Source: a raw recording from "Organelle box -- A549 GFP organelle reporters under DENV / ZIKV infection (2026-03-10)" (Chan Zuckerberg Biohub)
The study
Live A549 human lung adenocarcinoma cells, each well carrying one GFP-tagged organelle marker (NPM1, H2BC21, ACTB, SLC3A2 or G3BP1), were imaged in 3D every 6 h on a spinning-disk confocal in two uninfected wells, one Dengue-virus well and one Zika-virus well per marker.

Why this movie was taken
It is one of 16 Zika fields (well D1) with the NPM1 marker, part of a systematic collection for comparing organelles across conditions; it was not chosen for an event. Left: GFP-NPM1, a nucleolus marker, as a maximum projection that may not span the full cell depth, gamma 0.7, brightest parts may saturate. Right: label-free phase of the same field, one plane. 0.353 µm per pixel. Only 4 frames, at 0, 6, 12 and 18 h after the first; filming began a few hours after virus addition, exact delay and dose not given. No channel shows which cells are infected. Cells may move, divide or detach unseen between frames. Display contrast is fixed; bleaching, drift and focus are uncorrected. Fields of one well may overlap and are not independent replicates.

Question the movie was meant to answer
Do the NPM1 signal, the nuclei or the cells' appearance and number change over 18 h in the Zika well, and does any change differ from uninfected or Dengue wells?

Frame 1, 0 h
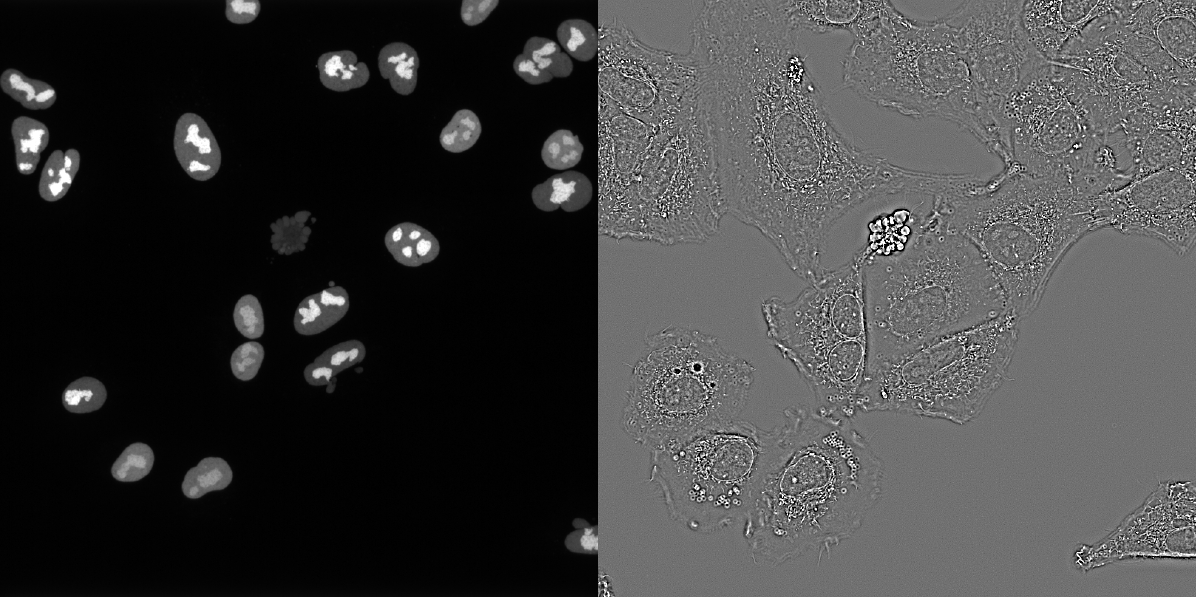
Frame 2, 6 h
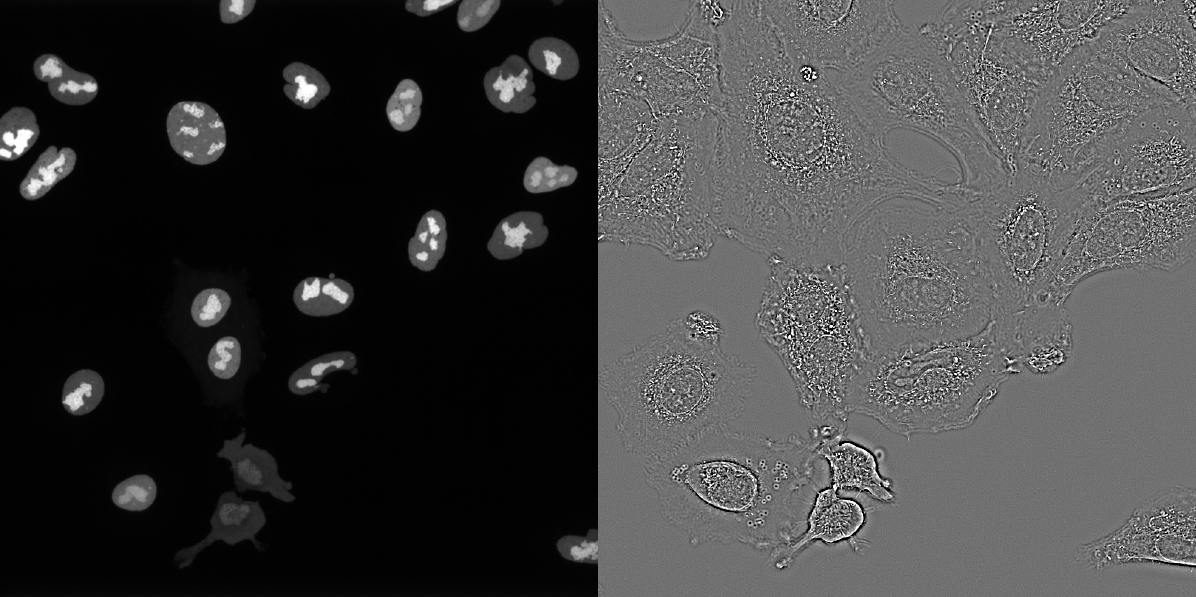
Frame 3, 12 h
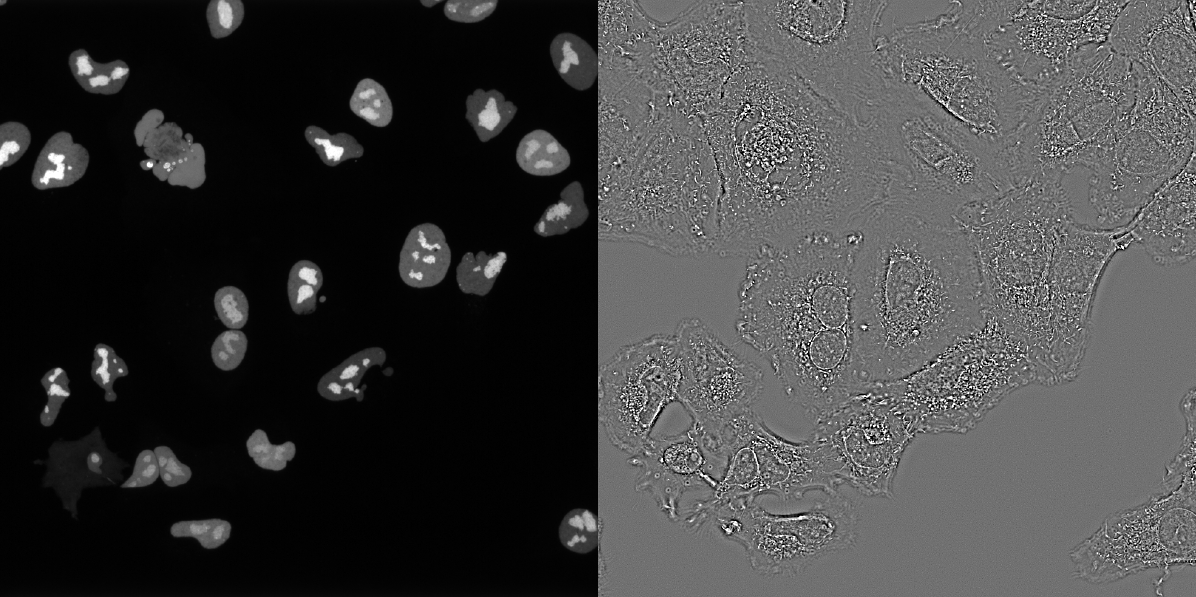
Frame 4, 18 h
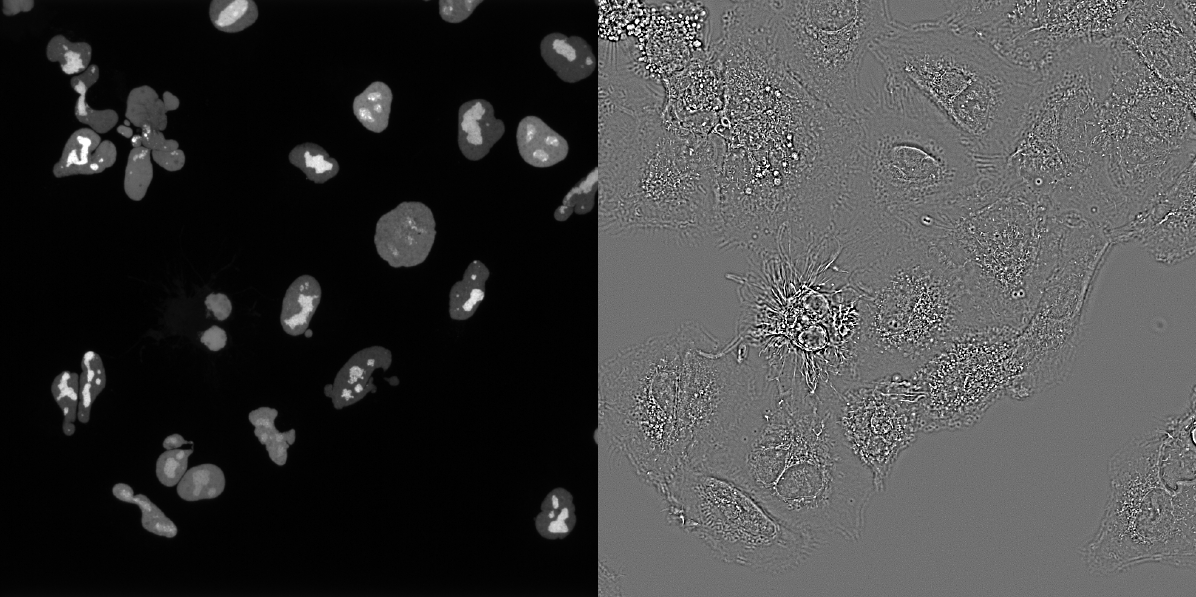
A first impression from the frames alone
Many nuclei become indented or scalloped by 12 h without losing compact nucleoli. Frames and earlier counts: indented nuclei rise from 1 of 17 at 0 h to 11 of 19 at 12 h and nearly half at 18 h, with several concave toward a dense granular mass, while most nucleoli stay compact. A second field of the same Zika well also peaked at 12 h, whereas uninfected fields stayed near one in five. Inference: a cytoplasmic force, or a softer lamina, acts on nuclear shape before and independently of nucleolar organisation. Zika replication compartments, crowded organelles or motility are candidates. A fall after 12 h, clearest in the second field, would suggest the deformation can reverse or that deformed cells are replaced by others.

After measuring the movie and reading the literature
Zika-well nuclei are often misshapen after dividing
In three views of one Zika-treated well, 17 of 19 nuclei whose cells had divided during filming were notched or lobed at 12 hours, against 5 of 22 that had not divided and 8 of 19 divided nuclei in uninfected wells, but whether the virus causes this is untested.

What could not be tested comes first: infection is unmarked, there is one Zika well, frames are six hours apart, and my lineage links were made by hand and unblinded. The family-level test of Zika against uninfected daughters came out not significant (p=0.09).

The nuclei do change shape. Automated outlines give 1 of 17 strongly concave at the start, 11 of 19 at 12 h and 12 of 25 at 18 h, matching the first reader. Two more fields of the well show the rise (8 of 13, 5 of 11 at 12 h); two uninfected fields (4 of 16, 3 of 17) and one Dengue field (0 of 15) do not. Nucleoli mostly stay compact, except in one giant nucleus that fragments.

A general force on interphase nuclei is only part of the picture. Sorting nuclei by whether their cell had divided during filming, 17 of 19 divided nuclei in the Zika fields were concave at 12 h, against 5 of 22 undivided ones (p=2.5e-5), in the same direction in each field (7/8 vs 3/11, 7/8 vs 0/4, 3/3 vs 2/7). In ZIKV_10, smooth undivided nuclei lie beside lobed sister pairs. Some daughters have bridges or micronuclei.

Evidence against a division-only account: all five concave undivided Zika nuclei became more concave from 0 to 12 h, two of them clearly concave at the start. Two more concave nuclei have unknown origin. Uninfected daughters are also less smooth than undivided neighbours (8 of 19 vs 0 of 9), and at 6 h Zika daughters are no worse than uninfected ones (3 of 6 vs 2 of 4). By 18 h 15 of 19 Zika daughters are concave against 4 of 15 uninfected. Per nucleus, Zika against uninfected daughters at 12 h is p=0.005. One uninfected field has 4 of 8 concave daughters, some from lobed mothers.

Concavities are more granular than the surrounding ring in 29 of 32 Zika nuclei, but also in 7 of 10 uninfected ones, so viral compartments are not identified. Reversal after 12 h is not supported.

Maximum projection can make a folded or tilted nucleus look notched, and might over-score newly divided cells; it should affect uninfected daughters alike.

The record reports none of this. The nearest opened work is Zika-induced mitotic defects in neural progenitors (PMC5180086). What is left as new is the frequency of concave daughter nuclei with compact nucleoli in A549 cells, relative to undivided neighbours. Seen: the association with division. Untested: viral cause and mechanism.

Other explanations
1. Cytoplasmic force or crowding on nuclei (first reader's view). For: all 5 concave undivided Zika nuclei worsened; phase texture higher in concavities than in the rest of the ring, 29/32 Zika nuclei, ratio 1.24, p=4e-5 (nuclei repeat over two times). Against: deformed uninfected nuclei trend the same way, 7/10, ratio 1.16, p=0.16; 17/22 undivided Zika nuclei not concave. Could act mainly on soft early-G1 nuclei. Contributor 0.4.
2. Aberrant mitosis (missegregation, bridges). For: bridges, micronuclei, fragmented giant; published Zika mitotic defects. Against: many deformed daughters show neither, bridges were not counted, no DNA channel. Main route 0.35.
3. Normal slow rounding after division, sampled at different delays. For: uninfected P 8/19 vs U 0/9, and no Zika excess at 6 h. Against: 15/19 vs 4/15 at 18 h; exact time since division was not matched. 0.3.
4. Field, well or clone heterogeneity. For: uninfected1_3 has 4/8 concave daughters, some from lobed mothers; one Zika well; p=0.09 by family. 0.35.
5. Segmentation, display or projection. Two masks give the same curated totals at 12 h, and shapes are plain by eye. A maximum projection can turn a folded or tilted nucleus into a notched outline and can hide folds seen face-on, so newly divided, less flattened cells may be over-scored; it would not by itself explain Zika vs uninfected daughters. As sole cause 0.05.

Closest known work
Nearest opened: PMC5180086, live imaging of Zika-infected human neural progenitors with more multipolar divisions, laggards, micronuclei and progeny death. Same: abnormality arising through division. Left as new: lasting concave outlines of daughter nuclei with compact nucleoli, compared with undivided nuclei, in A549 cells.
PMC5303270 (opened): Zika and Dengue cause supernumerary centriolar foci and spindle mispositioning in HeLa; fixed cells, no nuclear outline. Its Dengue result resembles Zika, whereas our one Dengue field is smooth.
PMC10754076 (opened): Zika concentrates ER into perinuclear compartments; passages returned do not report nuclear deformation.
PMC10766649 (opened): SUN2, nuclear envelope and flavivirus cytoskeletal rearrangement; nuclear shape not in passages read.
PMC10308086 (opened): nuclei round just after mitosis, then shaped by deformation; no virus. This makes misshapen daughters unexpected, but our uninfected daughters were also less smooth.
PMC8435300 (opened): Zika factories by EM; no indentation in passages read.
PMC7773337 (abstract only): failed membrane removal from mitotic chromatin gives misshapen nuclei; no virus.
Papers were read by passages, not in full.

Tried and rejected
Reversal after 12 h: not supported as a class effect (Zika P 17/19 then 15/19). The fall in ZIKV_10 coincides with new round daughters and two cells that appear dead, possibly the most deformed pair (inference). One undivided ZIKV_2 nucleus did become smooth (0.89 to 0.97).
Deformation requires division: rejected; 5/22 undivided Zika nuclei concave and all 5 worsened.
Virus-specific granular mass in the concavity: not shown; uninfected trend 7/10.
Deformation coupled to nucleolar loss: not supported, 0/48 deformed below contrast 1.5, but that set is uncurated and its 4 low-contrast 'smooth' objects may include fragments of the giant or dying nuclei.
Fragments, touching pairs, mitotic and dead cells inflating counts: removed by hand; effect stays.

